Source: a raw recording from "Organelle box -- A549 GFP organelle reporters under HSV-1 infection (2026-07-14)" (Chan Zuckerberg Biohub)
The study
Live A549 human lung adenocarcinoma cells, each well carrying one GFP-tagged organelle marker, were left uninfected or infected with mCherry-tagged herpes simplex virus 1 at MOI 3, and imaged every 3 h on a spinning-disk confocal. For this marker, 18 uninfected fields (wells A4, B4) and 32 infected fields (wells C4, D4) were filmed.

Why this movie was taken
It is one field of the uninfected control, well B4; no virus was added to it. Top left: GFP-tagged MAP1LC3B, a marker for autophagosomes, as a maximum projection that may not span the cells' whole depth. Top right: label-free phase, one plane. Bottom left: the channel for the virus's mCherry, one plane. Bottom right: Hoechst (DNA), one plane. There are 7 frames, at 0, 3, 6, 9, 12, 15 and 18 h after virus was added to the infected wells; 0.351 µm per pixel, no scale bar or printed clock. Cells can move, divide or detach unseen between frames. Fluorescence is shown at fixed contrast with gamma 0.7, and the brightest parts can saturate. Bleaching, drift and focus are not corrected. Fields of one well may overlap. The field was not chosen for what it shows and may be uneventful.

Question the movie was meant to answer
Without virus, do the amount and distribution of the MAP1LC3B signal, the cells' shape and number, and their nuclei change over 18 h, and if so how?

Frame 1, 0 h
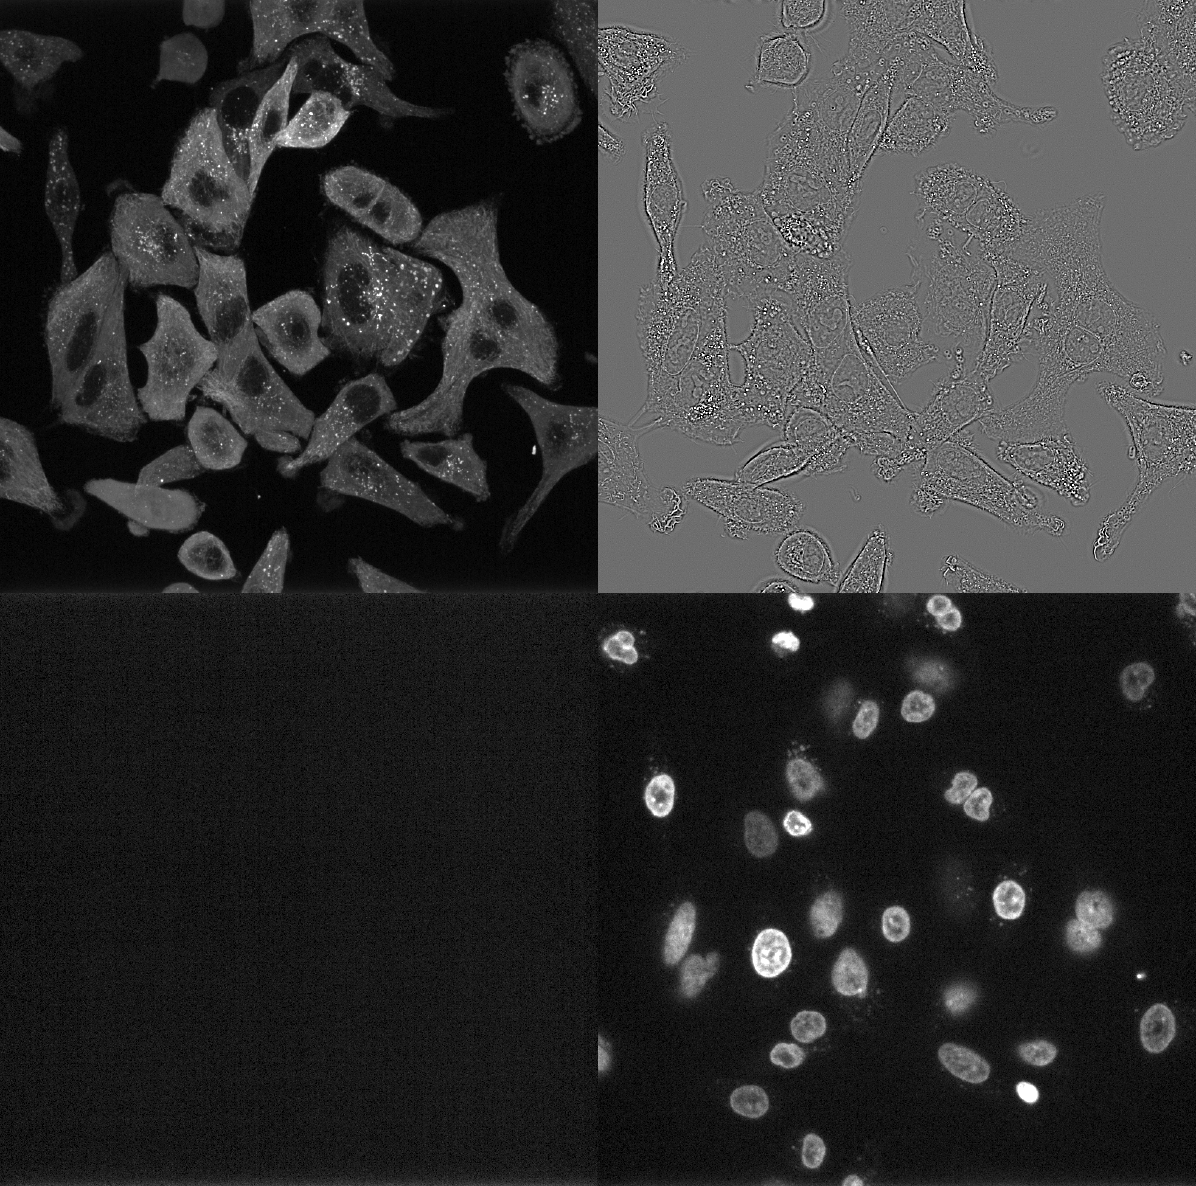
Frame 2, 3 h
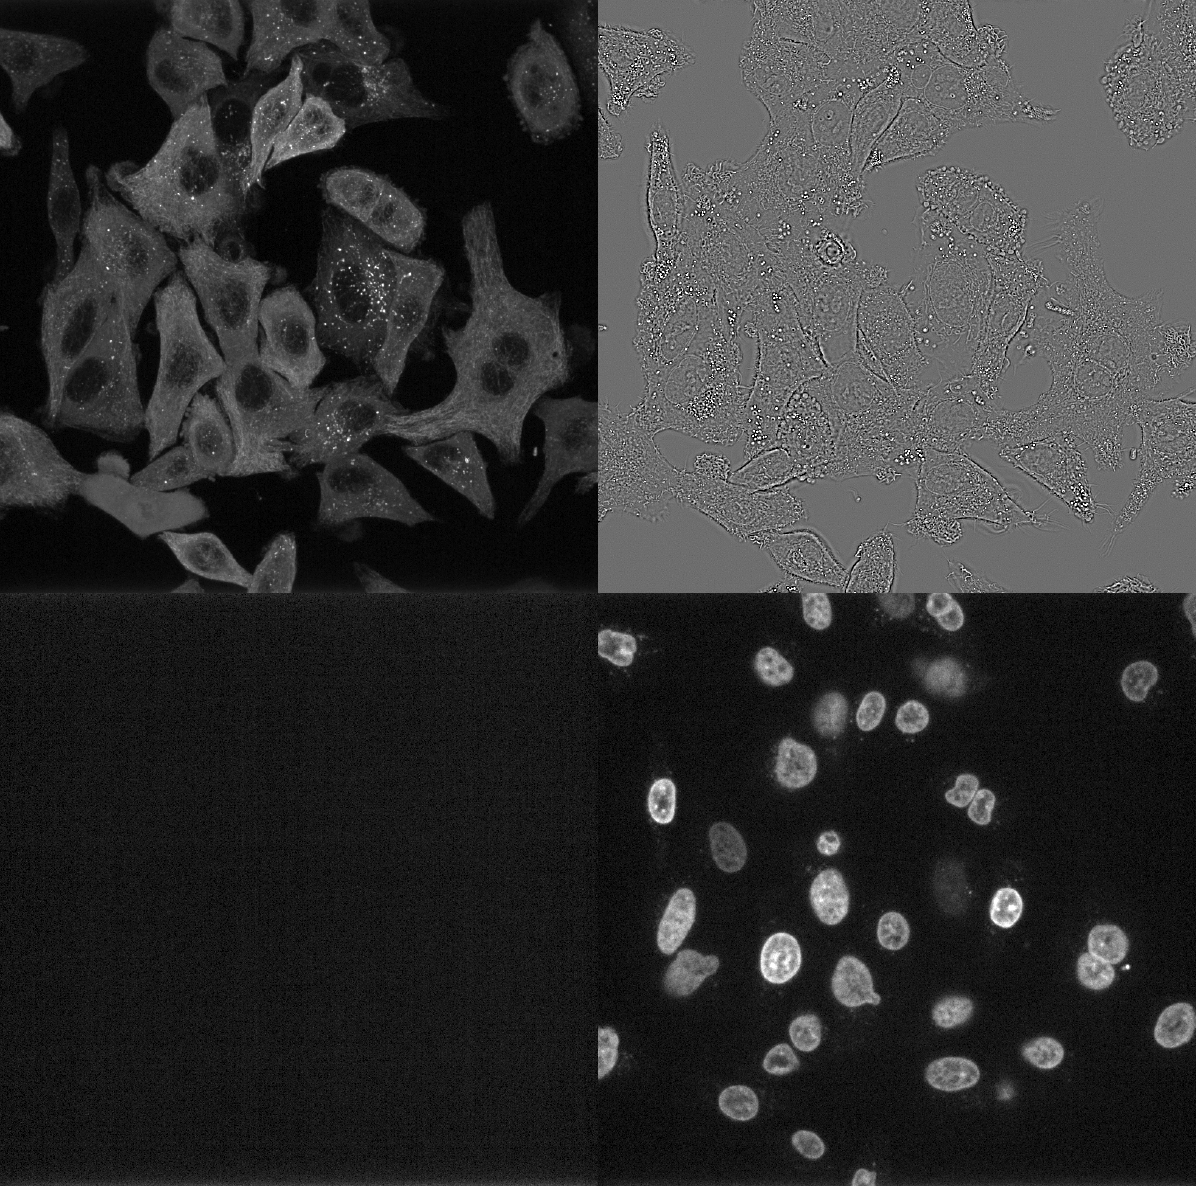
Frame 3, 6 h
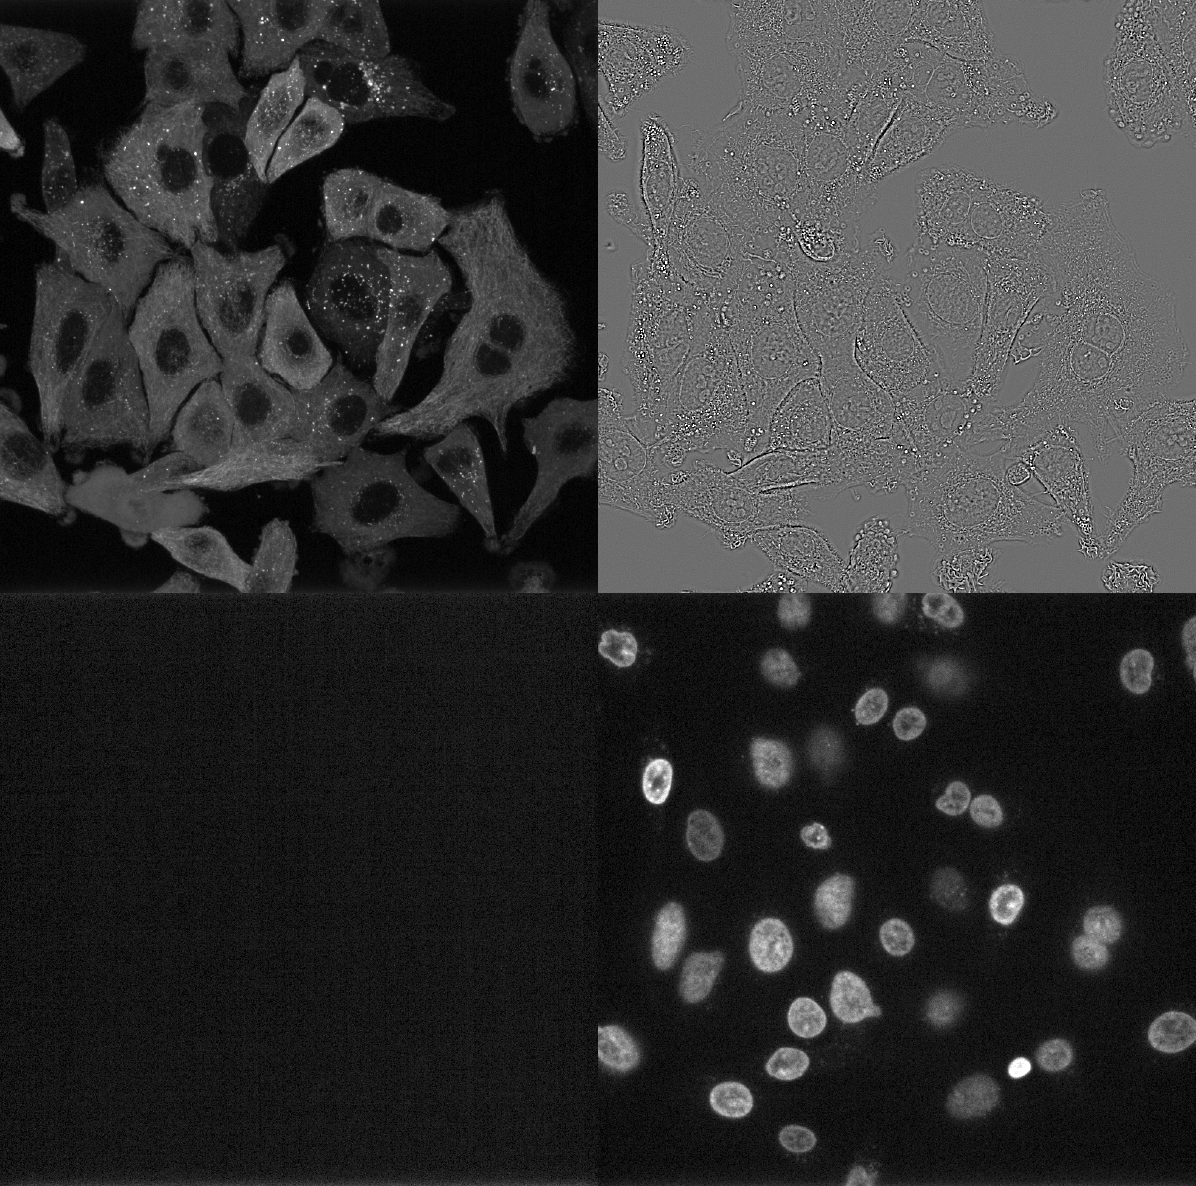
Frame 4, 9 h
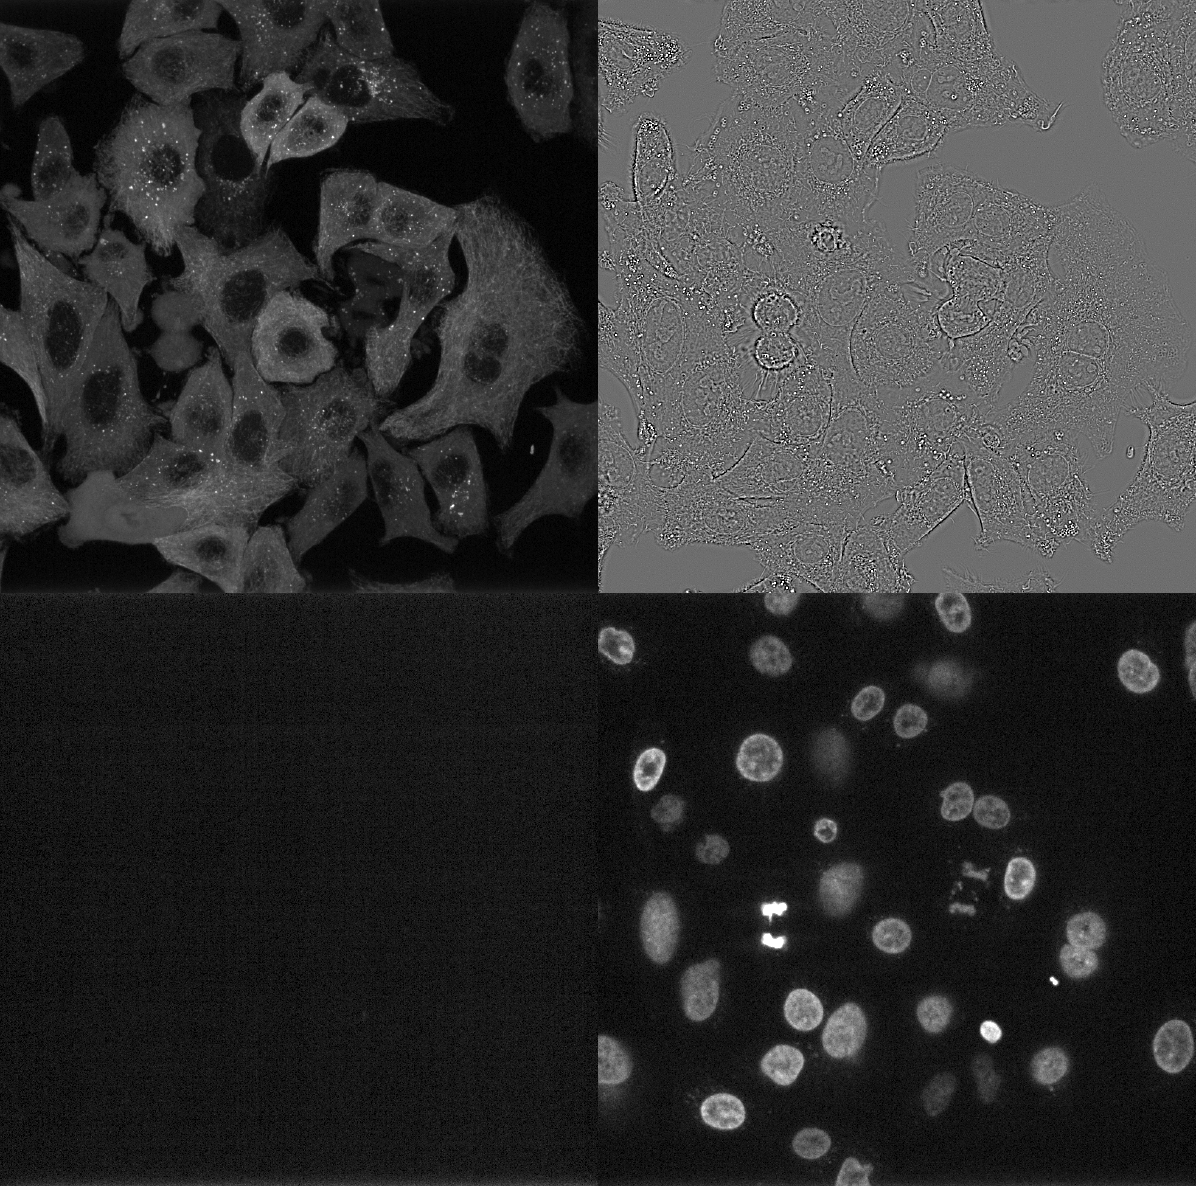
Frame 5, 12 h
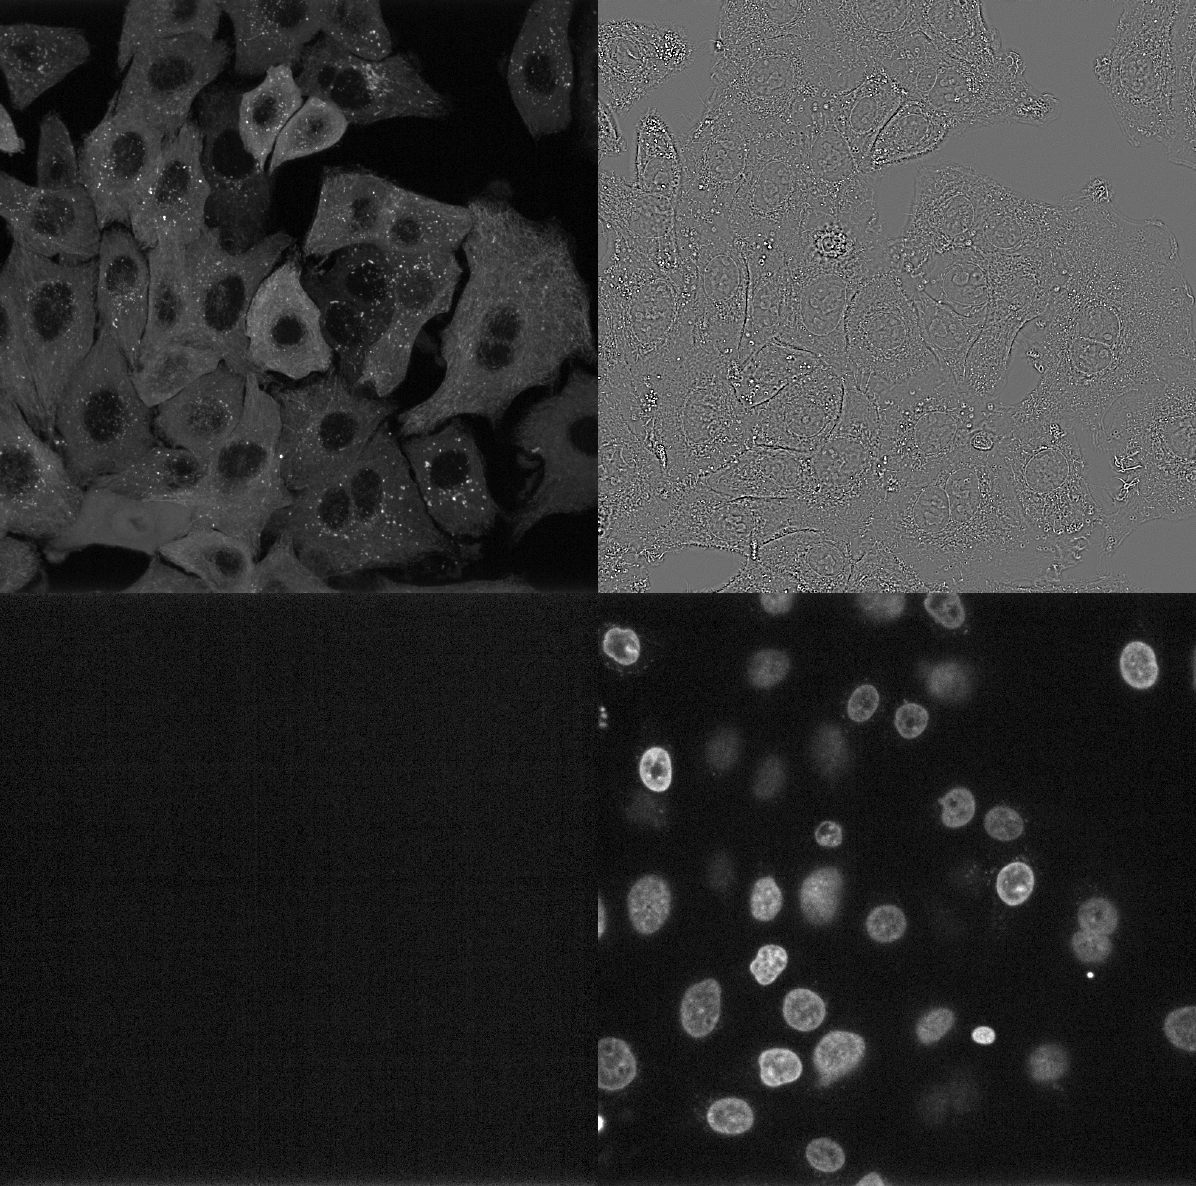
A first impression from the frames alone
A Hoechst-dim state appears to be inherited through mitosis. Seen: this cell's nucleus is much fainter than its neighbours' at 0 to 6 h. Its in-focus anaphase chromosomes at 9 h are about a quarter as bright as those of the other anaphase (notes), and the daughter nuclei are nearly unstained at 12 to 18 h. Condensed chromatin that is sharp yet dim argues against focus or decondensation as the only cause. Known: ABCG2 exports Hoechst, and A549 contains a Hoechst-low side population (PMC6000669). Inference: an inherited efflux state, or another stable difference in dye handling, which would be a live readout of a drug-efflux lineage.

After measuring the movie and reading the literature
Weak DNA staining passes to both daughter cells
In three uninfected lung cancer cells picked out because they were weakly stained with a DNA dye, both daughters were weakly stained too, but these films cannot tell an inherited dye-pumping state from simple sharing-out of a small amount of dye, or in part from focus.

What would show inheritance of an efflux state is missing: no efflux inhibitor, no ABCG2 stain, no total-DNA restain, no Hoechst z-stack, and no record of whether dye stayed in the medium. What can be asked is whether the chromatin is truly under-stained, and whether more than passive sharing is needed.

The first part holds, mainly on one frame. A large, LC3-spotted, uninfected cell with a faint nucleus divides at 9 h and leaves two faint daughters. Its interphase brightness is unreliable: Hoechst is one plane, not a projection, and the parent rises from 0.16 to 0.46 of the field median as it comes into focus. The daughters are blurred, and 2 of 15 brighter parents also gave two dim daughters. The anaphase is better evidence: both plates are sharp, yet their peak is 266 against at least 969 and 845 for the two other mitoses measured at 9 h. Defocus or decondensation alone is unlikely; a plane grazing tilted plates is a residual concern. In 12 matched mitoses, interphase brightness predicts mitotic brightness (rho 0.65), so dye content does differ between cells.

It recurs in 2 of 3 other uninfected movies, both of well A4. In the three strongly dim lineages, 6 of 6 daughters were dim, but I chose them for dimness and only one was caught dividing.

The mechanism is untested, and what could be tested does not favour efflux. In 19 divisions, only one with a very dim parent, daughters resemble parents (rho 0.76, within-field permutation p=0.003) and sisters resemble each other more than equally spaced neighbours (median |log ratio| 0.14 against 0.49). Sharing chromatin-bound dye predicts this. Dim parents did not lose a larger fraction across division (rho 0.16, p=0.52), though focus affects that measure (rho 0.50). Rank retention over 12 h is high in A_4_1 (0.82) but poor in the main movie (0.20). Vesicular trapping is suggested by puncta, but they overlap LC3 in only 3 of 7 frames, none in the main movie.

Heterogeneity is expected. A549 has a drug-sensitive Hoechst-low fraction (PMC6000669); nearest is PMC5113006, where staining is continuous and clones from ABCG2-high and ABCG2-low cells regenerate both types. What is left is a live view through one mitosis; a limited search found no such film.

Verdict: under-stained mitotic chromatin is seen, likeness of daughters is seen in a few selected lineages, and heritable efflux is untested. Practically, single-plane Hoechst will under-count some nuclei here.

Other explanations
1) Inherited efflux state (ABCG2 or similar), about 12%. For: low dye in condensed chromatin; 3 selected lineages; A549 contains an inhibitor-sensitive Hoechst-low fraction. Against: no pump data; continuous staining; no extra loss across division in dim parents; likeness of parent and daughter is present in ordinary-brightness cells; A549 clones from ABCG2-high and ABCG2-low cells regenerate both phenotypes (PMC5113006). Depending on field and time, 0 to 18% of nuclei fall below 0.35 of the median, many of them blurred, so similarity to published side-population sizes means nothing.
2) Single-plane or focus artefact alone, about 13%. For: parent brightens as it comes into focus; daughters blurred; 2 of 15 brighter parents give equally dim pairs; retention tracks focus change. A plane grazing a tilted plate could also lower its peak while keeping edges sharp. Against: both plates are dim, edges are sharp; interphase dimness predicts mitotic dimness; sharp dim nuclei exist.
3) Dye trapped in vesicles or other altered dye handling in spread, LC3-spotted cells, about 10%. For: Hoechst-channel puncta near dim nuclei; one infected-well cell with dim nucleus and many bright puncta at 0-6 h; puncta coincide with LC3 above shifted controls in 3 of 7 frames tested (p=0.024 to 0.036, uncorrected). Against: 4 of 7 do not (p=0.066 to 0.43), including both main-movie frames; bright cells have puncta too; they may be autofluorescence.
4) Lower DNA content alone: implausible for a 3- to 4-fold deficit in a large dividing cell (inference).

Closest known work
Nearest, opened: PMC5113006, A549 with Hoechst 33342 and an ABCG2 inhibitor. Same: cell line, dye, continuous low-to-high staining; side population 2 to 20% depending on days since passage. Differs: flow/imaging-cytometry snapshots, no lineages through mitosis; clones from ABCG2-high and ABCG2-low cells all contained both phenotypes after 30 days, against permanent inheritance but not against memory over one division. LEFT AS NEW: only the live view of a dim nucleus through a sharp dim mitosis into two dim daughters; the cause is not new and not shown.
PMC6000669 (opened): A549 side population 5.93%, 0.32% with verapamil; sorting, no filming.
PMC2234429 (opened): expression profile of A549 side population; no lineages seen in the passages read.
PMC6123973 (opened): live Hoechst DNA-content imaging; says live cells efflux Hoechst to varying degrees, suggests z-stacks and efflux inhibitors, shows lagging chromosomes. No dim-lineage report in the passages read.
PMC3240619 (abstract only): a drop in Hoechst helps detect dividing cells.
PMC11468280 (abstract only): long-term live Hoechst imaging.

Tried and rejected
Extra dye loss in dim parents: not found (rho 0.16, p=0.52), while retention does track focus change (rho 0.50, p=0.03). Hoechst versus surrounding GFP: weak (0.06 to 0.50 over 12 field-times). Versus nuclear area: inconsistent (-0.31 to 0.29). Versus edge sharpness: weak, mostly positive (-0.29 to 0.40). Puncta overlap with LC3: 3 of 7 frames only. Rank retention in the main movie poor at 12 and 18 h (0.20, 0.11; automated linking errors possible). Parent match for the mitotic figures was automatic nearest-nucleus and failed for 2 of 14, including the focal cell, whose identity rests on GFP continuity. Machine-detected divisions contained false pairs (lobed or merged nuclei), removed by eye. Infected movies not used for inheritance because nuclei are remodelled. Strongly dim nuclei that did not divide or later brightened were not systematically counted.

